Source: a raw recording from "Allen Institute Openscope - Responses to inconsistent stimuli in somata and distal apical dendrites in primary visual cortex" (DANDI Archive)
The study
Head-fixed mice on a running disc were habituated over days to visual sequences with consistent features. Inconsistent events were then introduced over imaging sessions, with two-photon calcium imaging of cell bodies or distal apical dendrites of layer 2/3 or layer 5 pyramidal neurons in primary visual cortex.

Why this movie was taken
It is one clip of many, not chosen for what it shows, from session 2 of 3 of an awake male mouse (413663, Cux2-CreERT2;Camk2a-tTA;Ai93, 89 days old). The plane, 50 µm deep, holds layer 2/3 distal apical dendrites, perhaps with a few cell bodies. GCaMP6f brightens when calcium rises with activity. Left: fluorescence, fixed contrast. Right: dF/F against each pixel's median in this clip, black 0% to white +44%, dim pixels damped. Squares flow rightward (nasal to temporal) at 50 degrees/s throughout; from 18.6 to 21.6 s, 25% reverse direction. Recorded running velocity is 0 cm/s throughout; pupil diameter is 0.44-0.51 mm (2 s means). The clip lasts 47.58 s (160 frames, about 0.3 s apart), each averaging 9 raw frames, so faster events are blurred. Pixels are 1.04 µm; the stack is motion-corrected and smoothed, with no bleaching correction.

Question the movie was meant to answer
Does dendritic calcium signal change around the inconsistent flow, and if so where and when?

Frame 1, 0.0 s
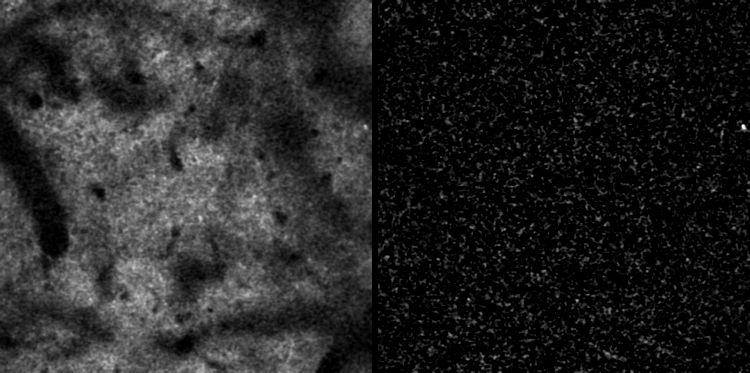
We are in layer 1 of primary visual cortex, where layer 2/3 pyramidal neurons spread their apical tufts. The GCaMP6f-filled dendrites merge into a fine, bright neuropil, and unlabelled blood vessels cross it as dark channels, with smaller dark profiles that are probably capillaries or unlabelled cells. From other work, tufts receive long-range feedback from higher visual areas and thalamus, are restrained by layer 1 and somatostatin interneurons, and raise calcium through NMDA receptors, voltage-gated channels and back-propagating spikes. Visual drive reaches these neurons mainly through their more proximal dendrites, so the tuft is a plausible place for expectation to meet input. The experiment will test this by reversing a quarter of the squares in a learned, coherent flow.

For now the flow is consistent and the mouse is still, so locomotion is not driving activity. Most of the tuft is near its usual calcium level, because dF/F shows only fine, scattered speckle that looks like noise. One spot a few micrometres across, at the margin of the field away from the large vessel, is strongly active. It is too small for a cell body and is probably a dendritic segment cut in cross-section. One frame cannot show whether this calcium is local or shared along its branch, or when it began.

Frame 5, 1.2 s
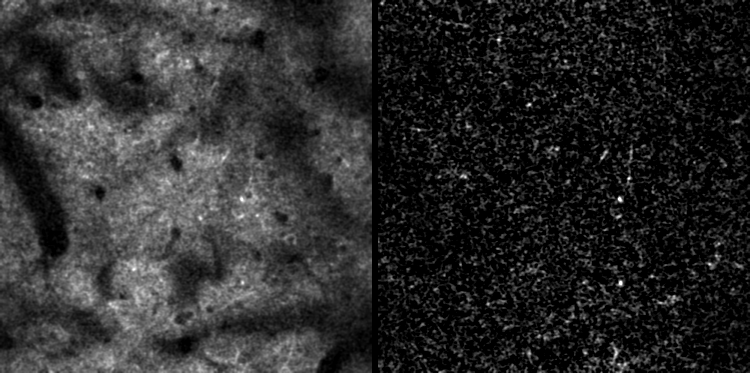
Several tuft branches of layer 2/3 neurons became active together late in this interval, while the flow was still consistent and the mouse was still. By 1.2 s, calcium had risen in thin segments, one running a few tens of micrometres, and in compact spots roughly in line with it, with others farther off, all near baseline 0.3 s earlier. The thin segments are probably dendrites lying in the plane, and the spots branches crossing it. A spike burst back-propagating into one neuron's tuft could light such separated pieces together, but so could common input to several neurons. Active axons or a slight depth shift remain possible.

Before this, the marginal spot had almost vanished by 0.3 s, when another lit alone near the opposite vessel and was gone by 0.6 s. These are isolated, brief events, so "strongly active" suggested too much persistence for the first spot. Coordinated activity here does not need a reversal, giving a baseline for the later test.

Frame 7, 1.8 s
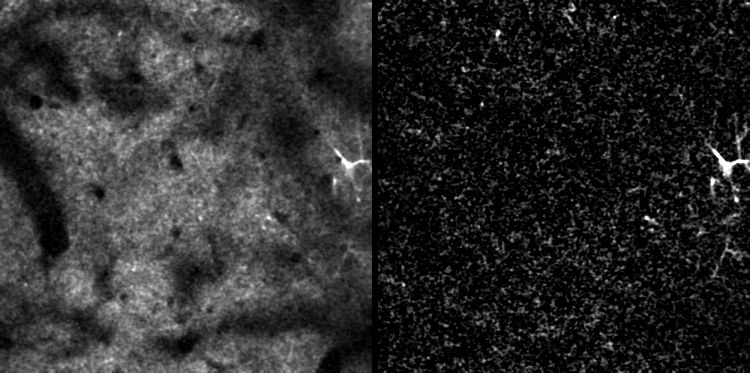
One layer 2/3 pyramidal neuron probably fired a strong burst that flooded much of its tuft with calcium. Between 1.5 and 1.8 s, a thick forked dendrite at the field margin opposite the large vessel went from near baseline to bright enough to stand out in raw fluorescence. Finer branches and spots fan out around it, with another forked branch roughly 80-100 µm away. The thick fork is probably where the apical trunk divides, though a shallow cell body is possible. A back-propagating burst, perhaps boosted by a dendritic calcium spike, would explain such shared activation. The 0.3 s averaging hides where it began, and the more distant branch could belong to another neuron. The vessels stay in place, so a depth shift is an unlikely cause.

The branches active at 1.2 s had mostly faded by 1.5 s, when a small cluster beside the large vessel lit briefly. Flow is still consistent and the mouse still, so even a tuft-wide event needs neither reversal nor running.

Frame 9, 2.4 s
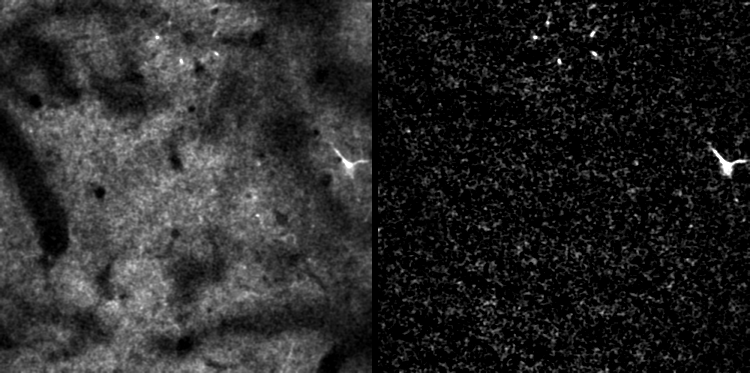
The tuft neuron at the field margin is clearing calcium from its thin branches faster than from its thick fork. By 2.1 s its finer branches and the distant forked branch had nearly vanished, leaving the fork and one nearby spot. By 2.4 s that spot had almost gone too, while the fork stayed bright in raw fluorescence. Thin dendrites have more membrane per volume, so pumps and exchangers probably empty them sooner. A larger calcium load in the fork, or continued firing that no longer invades the fine branches, would look similar. The dF/F display is saturated there, so it cannot show how far the fork itself has decayed. This pattern fits a trunk division, though it does not exclude a shallow cell body.

Elsewhere, about five compact spots within roughly 60 µm brightened together between 2.1 and 2.4 s, far from the fork. They are probably branches of a second neuron's tuft crossing the plane. Activity is passing between separate dendritic groups under unchanged flow.

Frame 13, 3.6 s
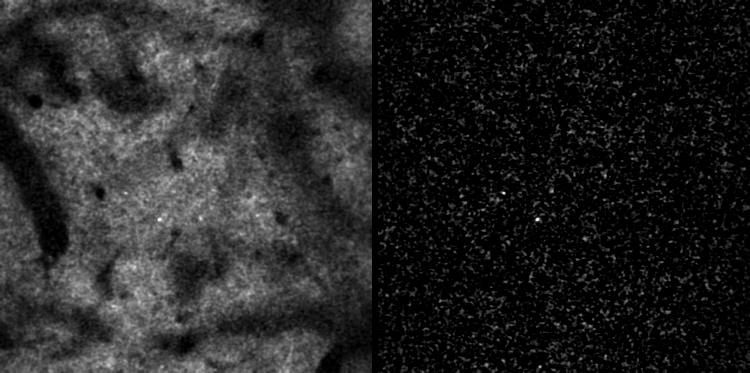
The tuft neuron at the field margin has returned to baseline, clearing from its arms inward. By 2.7 s its two arms had thinned and dimmed, by 3.0 s mainly the junction and a thin curved process beside it remained, and by 3.3 s only a faint patch was left. This supports the idea that thin processes empty first, as their larger surface-to-volume ratio predicts, though a larger load or longer firing at the junction would still fit. The junction looks roughly 10 µm across, wide for a dividing layer 2/3 trunk, so a shallow cell body or an obliquely descending trunk deserves more weight than I gave it.

The five-spot group had gone by 2.7 s, so it probably carried a smaller calcium load. Different small groups then lit briefly: near the large vessel, and at 3.0 s as short segments mid-field. Only two spots, about 40 µm apart, are active now, under unchanged flow.

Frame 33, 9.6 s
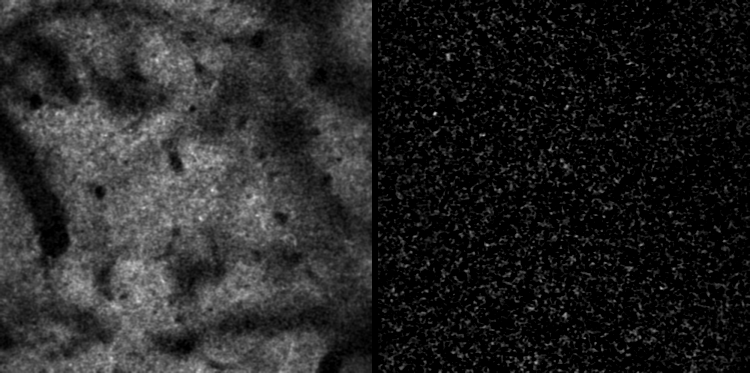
Small sets of tuft branches took turns over these six seconds, and the set that fired at 1.2 s fired again. By 6.9 s calcium had risen in the same column of spots and thin segment, at the same sites but roughly 40% weaker, with a separate short segment near the upper margin; nearly all had faded by 7.2 s. The return of one arrangement over more than 100 µm favours a single tuft, or a stable group of co-driven branches, over unrelated local inputs.

The other sets were smaller. A pair of spots less than 20 µm apart in the upper field was bright at 4.2 s. Four pieces within about 80 µm near the large vessel's lower end lit at 5.4 s, and three short segments mid-field at 8.1-8.4 s. A spot closer to the vessel stayed visible from 5.4 to 6.6 s, perhaps a bouton or crossing branch driven repeatedly. The forked dendrite at the margin gave only a faint trace at 4.8 s. By 9.6 s only occasional spots stood out. Weak field-wide rises, as at 4.5 and 7.5 s, also appear inside the unlabelled vessels, so they are partly out-of-focus light. Flow remains consistent.

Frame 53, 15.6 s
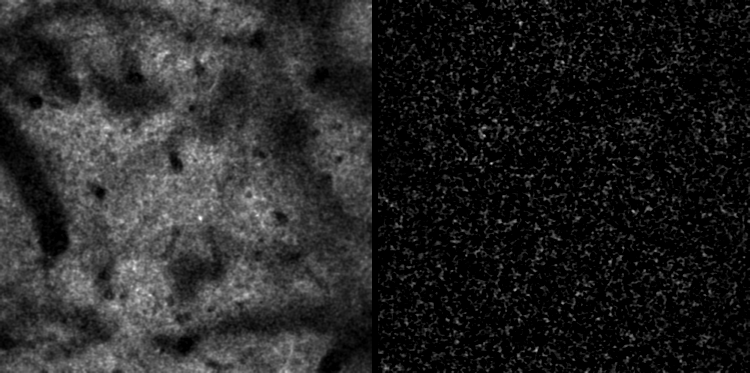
Tuft branches produced their widest activity since the first seconds just after this interval began, still under consistent flow. By 9.9 s calcium had risen in about eleven spots and short segments, several clustered in the upper field and others near the large vessel and the lower margin, from a quiet plane at 9.6 s. Most stayed active in the same places at 10.2 s and had nearly gone by 10.5 s. The main pieces spread over nearly 300 µm, about the mean width of a layer 2/3 apical tree [PMC10068292], so one large tuft invaded by spikes is possible, and several co-driven neurons equally so.

Smaller groups followed. The close pair of 4.2 s was bright again at 12.0 s, and the group near the vessel's lower end returned at 12.3 s. About five pieces lit at 13.2 s, including a thin dendrite some tens of micrometres long. Such returns suggest that the same branches are recruited repeatedly, rather than new ones at random. From 13.8 s only isolated spots or pairs appeared, and a faint cluster about 20 µm across is present now. A multi-branch event therefore needs neither running nor a reversal.

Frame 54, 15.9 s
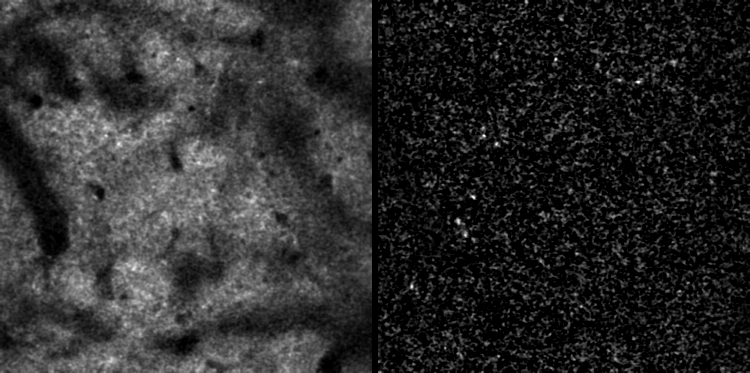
Scattered tuft branches across much of the plane became active almost together, still 2.7 s before the reversal. By 15.9 s, calcium had risen in about nine compact spots. Three lie within roughly 40 µm beside the large vessel, one lies beyond that vessel's lower end, two sit about 80-100 µm away, and three more are in the far upper part of the field. The faint cluster at 15.6 s sits where one of these pairs now stands, so that activity may have been starting then rather than being background. The spread rivals that of the 9.9 s event, but the sites differ and the active pieces are smaller.

Spots this small are probably thin branches crossing the plane, or boutons. Those nearest the vessel could share one tuft flooded by a small burst. The whole set spans about 350 µm, more than the mean width of roughly 290 µm for a layer 2/3 apical tree [PMC10068292], so several neurons sharing input are more likely. The signal also stepped up across the field, inside the vessels too, so part of that rise is out-of-focus light. Coordinated activity therefore still arises under expected flow and without running.

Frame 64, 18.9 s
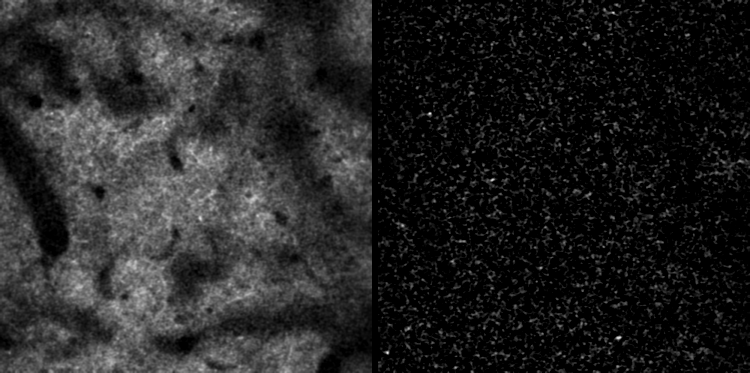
Several sets of tuft branches fired in turn before the reversal, but its first 0.3 s brought only a weak signal in a dendrite already known to be active. By 16.2 s most spots of 15.9 s had faded, leaving the one below the large vessel's end, now with short pieces at the lower margin. By 16.5 s dendritic segments tens of micrometres long had lit near the upper margin, one bright enough to show in raw fluorescence. By 16.8 s that segment had faded and a differently oriented one beside it was bright, while two spots persisted. Successive bursts in neighbouring tufts would produce this handover; the small vessels and dark profiles keep their sharpness, so a depth shift is not needed. Scattered spots and short segments lit briefly from 17.1 to 18.3 s.

At 18.9 s the tufts are quiet apart from a few spots and a faint, streaky patch at the margin opposite the large vessel, absent at 18.3 s. It lies at the site of the forked dendrite that fired at 1.8 s, which is probably beginning to fire again. That could be an early response to the reversal, but this dendrite also fired under consistent flow, and feedback-driven signals may need longer to build.

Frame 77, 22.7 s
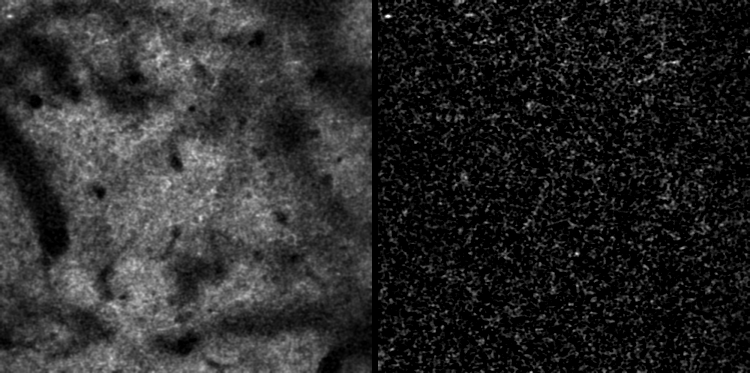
Two sets of tuft branches fired during the reversed flow, and both had already fired together under consistent flow. By 19.1 s, about half a second into the reversal, calcium filled the forked dendrite at the margin opposite the large vessel, the one that fired at 1.8 s. It reached about 47% dF/F, against nearly 80% then. Its arms again cleared before its junction, little remained at 19.7 s, and it was at baseline by 20.0 s, supporting faster clearance from thin processes. At 19.4 s a thin trail up to about 100 µm long led away from it, and a bright pair of spots lit about 170 µm off.

From 20.6 to 20.9 s about ten spots and short segments became active, mostly toward the upper field. They are largely the set of 9.9-10.2 s, in the same places but weaker. Feedback signalling the mismatch could have recruited these established groups in turn, and the fork's timing would suit a visual response. Ongoing bursting explains both equally well, because neither set is new or stronger than before. The tufts were quiet by 21.2 s and stayed mostly so. Now only one corner spot and weak thin segments are active, with no clear response to restored flow yet.

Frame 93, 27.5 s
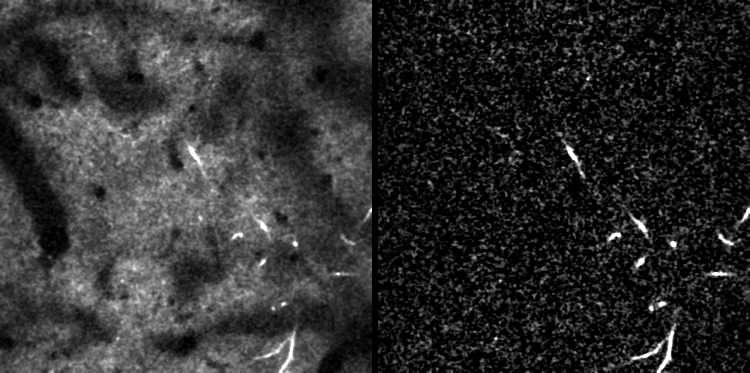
One layer 2/3 neuron probably fired a strong burst that filled its tuft with calcium, almost 6 s after the flow became consistent again. By 27.5 s, a fork at the lower field margin and about ten segments and spots had become active, many bright in raw fluorescence and averaging nearly 60% dF/F. They were near baseline at 27.2 s, when only a short unrelated segment was active. They span roughly 250 µm, and several segments point toward a common area, with the fork opening away from it. This layout suits one tuft spreading from a trunk below the plane, though co-driven neighbours remain possible. None of these pieces had been active before in the clip as a group.

Earlier, the set near the large vessel's lower end returned at 23.9-24.2 s, and the forked dendrite at the opposite margin fired weakly at 24.2 s. A thinner branch system followed at 26.0 s, when calcium rose along a broken, curved dendrite over about 130 µm, with side branches and one bright spot, and cleared by 26.6 s, suggesting a smaller load.

So long a delay makes a direct response to restored flow unlikely, and such a strong event here weakens the case that the reversal drove the fork at 19.1 s.

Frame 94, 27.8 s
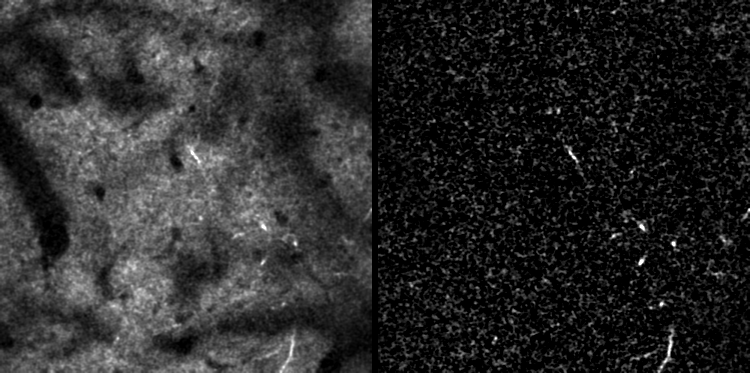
The tuft flooded at 27.5 s is already losing its calcium, so the burst probably ended within about 0.3 s. All its pieces dimmed together in place, to a bit under half their peak on average, and no comparable new branch group joined. That shared rise and fall strengthens the case for one neuron, though co-driven neighbours could also do this. In sparsely labelled layer 5 tufts, branches of one neuron rise together in the same way [PMC6974354].

The loss is uneven. The horizontal segment on the side away from the large vessel and the fork's thinner arm keep only about a third of their signal, while the fork's thicker arm and several compact pieces keep about half. Faster clearance from thin branches, as at 2.4 s, fits this, although a larger load or slight saturation in the brightest pieces could mimic it. The overall rate needs no optical explanation. GCaMP6f fluorescence has fallen by half in about 0.14 to 0.35 s in visual cortex cell bodies [PMC4177405], and the small vessels and dark profiles keep their sharpness.

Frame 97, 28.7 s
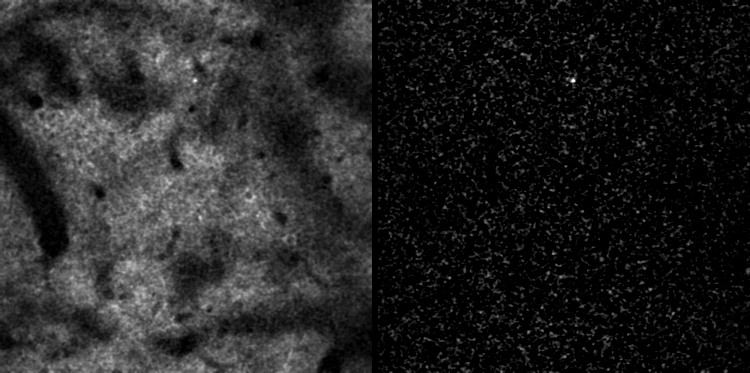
The flooded tuft has returned to baseline, faster than the fork of 1.8 s. By 28.1 s only about a tenth of its peak signal remained, mostly in the fork and one compact spot, and by 28.4 s the plane was nearly silent. The earlier fork took about 1.5 s to clear, so these branches probably carried less calcium, were thinner, or stopped firing sooner. The signal roughly halved in the first 0.3 s and fell about fourfold in the next, which is within the range of GCaMP6f decay [PMC4177405], so calcium clearance alone can explain it.

At 28.1 s a short segment beside the fork, roughly 20 µm long, and a few mid-field spots became active. They are not new branches: the segment had lit at 17.7 and 26.0 s, and two of the spots at 3.0 and 20.9 s. They are probably other neurons' branches taking their turn rather than parts of the fading tuft.

Now one isolated spot is active far from the fork, where the brightest spot of the curved dendrite lit at 26.0 s. A branch can thus be active alone or with its neighbours. With the flow consistent for about 7 s, this again looks like ongoing activity, not a lasting after-effect of the reversal.

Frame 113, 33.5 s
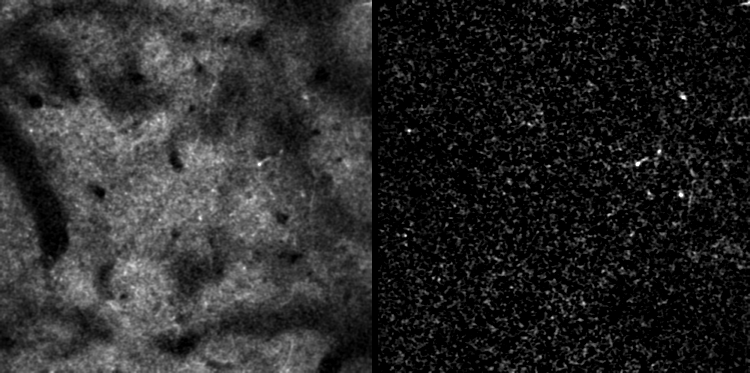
After about 2.5 s of near-silence, several sets of tuft branches fired in turn, and most of them had fired before. Three short segments lit at 31.4 s. By 31.7 s calcium filled the five-spot group that fired at 2.4 s, in the same places and equally strongly, and it was fading by 32.0 s as two aligned segments lit at the lower margin, roughly 300 µm away. The close pair of 4.2 and 12.0 s returned at 32.3 s. By 32.6 s the forked dendrite opposite the large vessel was weakly active, with a mid-field segment and a tight cluster of spots.

Now another set is active: a short dendritic segment ending near a bright spot, with other spots within about 100 µm and one beside the large vessel. Exact return of the five spots after 29 s favours one tuft, or a stable set of co-driven branches, over chance. Small dark profiles stay equally sharp, so a focus change is an unlikely cause of the turnover.

This wave comes 10-12 s after flow became consistent again. Its delay, and its reuse of branches active before the reversal, favour ongoing, clustered bursting over a stimulus response.

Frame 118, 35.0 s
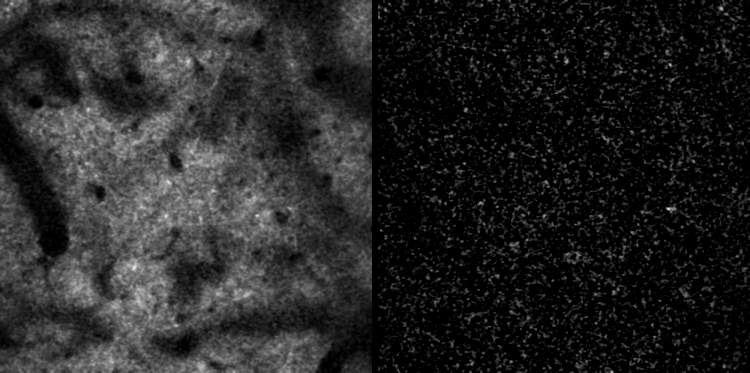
The set active at 33.5 s grew into a larger tuft event, probably a burst in one layer 2/3 neuron, with the known forked dendrite joining it. By 33.8 s the short bent segment was brighter, a curved, branched process beside it had filled with calcium, and a horizontal segment lit strongly at the margin opposite the large vessel. These pieces span about 110 µm and rose together, so a burst invading a shared tuft fits, while co-driven neighbours remain possible.

The thick junction at that margin is the fork of 1.8 and 19.1 s. It peaked at 33.8 s and had lost more than half its signal by 34.1 s, while the bent segment and thin branches stayed nearly as bright. The fork fired without the bent segment at 19.1, 24.2 and 32.6 s, so it probably belongs to a different neuron. Its earlier fading here therefore does not contradict the inward clearance seen before.

A spot beside the large vessel, over 200 µm away, was bright from 33.5 to 34.1 s in step with the set, perhaps a co-driven cell. By 34.4 s almost everything had gone, a fast fall, with vessels and small profiles unchanged. Near-silence followed, with one tiny segment now active.

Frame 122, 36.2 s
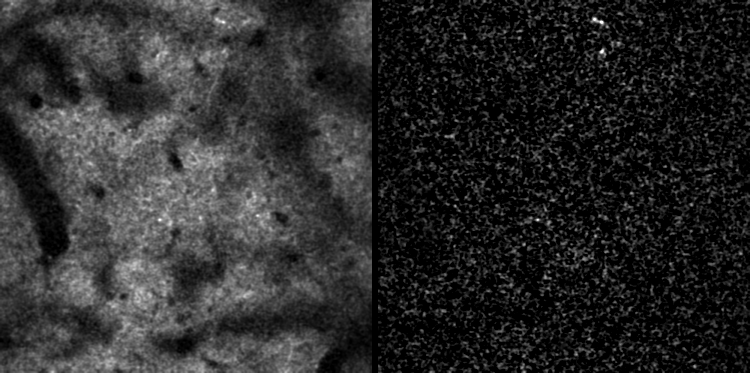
Small groups of tuft branches are taking turns again after the near-silence, still under restored, consistent flow with the mouse still. The tiny segment at 35.0 s had gone by 35.3 s. By 35.6 s, calcium had risen in two spots less than 20 µm apart in the upper field, the pair already seen at 4.2, 12.0 and 32.3 s. They brightened by 35.9 s, when a thin curved segment about 25 µm long stood out close to the 35.0 s site, perhaps on the same branch. Both groups have now faded, and a short segment and a spot about 30 µm apart are active near the upper margin, the segment bright in raw fluorescence.

The two spots of the pair keep lighting together at unchanged places, so they are probably two crossings of one branch, or boutons of one axon, rather than independent inputs. The new sites lie roughly 80 µm from them; bursts in neighbouring tufts, or input reaching one branch after another, could explain the handover. Nothing here approaches the 33.8 s event, and the delay of over 14 s argues against a direct response to the reversal.

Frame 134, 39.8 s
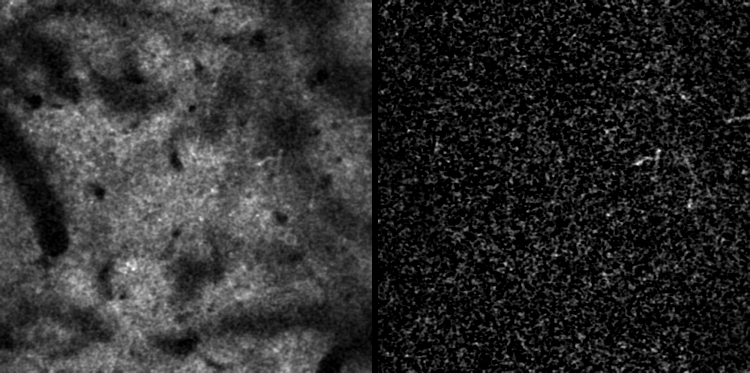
The tuft that fired at 33.8 s fired twice more, about 3 s apart. By 36.8 s, calcium had filled the same bent segment, the straight one at the margin opposite the large vessel, the thin branch between them and several nearby pieces, together spanning about 160 µm, at least as strongly as at 33.8 s. All had faded by 37.4 s. Now the bent segment, the margin segment and parts of the thin branch are active again in the same arrangement, but at about half that strength.

Three firings in one arrangement are good evidence for a shared tuft, although co-driven neighbours could also repeat. The weaker latest event suggests fewer spikes or poorer invasion of the branches. The spot beside the large vessel joined at 36.8 s, as it did at 33.8 s, but has not clearly returned. The nearby forked dendrite was weakly active at 36.5 s, one frame before the set, so the two may share input without being one cell.

Between these events the close pair of 35.6 s lit again at 38.3-38.6 s, with a tiny mid-field spot. Recurrence 15-18 s after the reversal again favours ongoing bursting.

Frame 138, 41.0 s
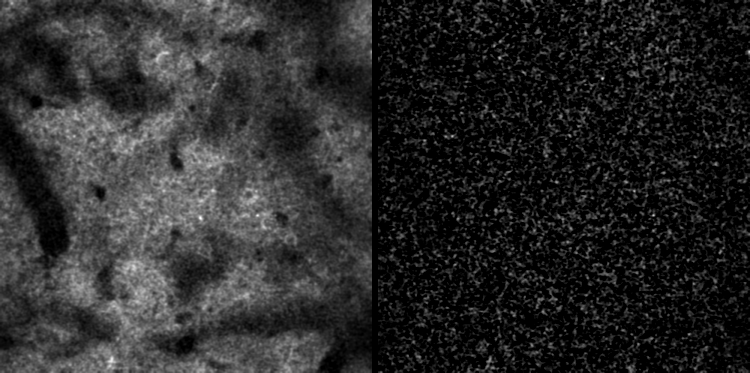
The weaker tuft event held its strength for another 0.3 s while neighbouring sites joined, and then ended, leaving the plane almost silent by 41.0 s. By 40.1 s the bent segment and the margin segment were about as active as at 39.8 s. The forked dendrite, roughly 90 µm from the bent segment, became weakly active, with faint neuropil near it, a segment at the lower margin, and the spot beside the large vessel.

That vessel-side spot had also joined the set at 33.8 and 36.8 s, so its return makes the repeated grouping stronger. It lies up to about 350 µm from the margin segment, wider than the mean layer 2/3 apical tree of about 290 µm [PMC10068292], so it probably belongs to another neuron or an axon sharing the input. The fork, which can also fire alone, is probably another neuron too. Thus one tuft may be firing within a small co-driven group.

The signals faded in steps, to faint remnants and a clear vessel-side spot at 40.4 s and to baseline by 40.7 s, as expected for GCaMP6f. Only weak traces remain. Flow has been consistent for over 19 s, again pointing to ongoing activity.

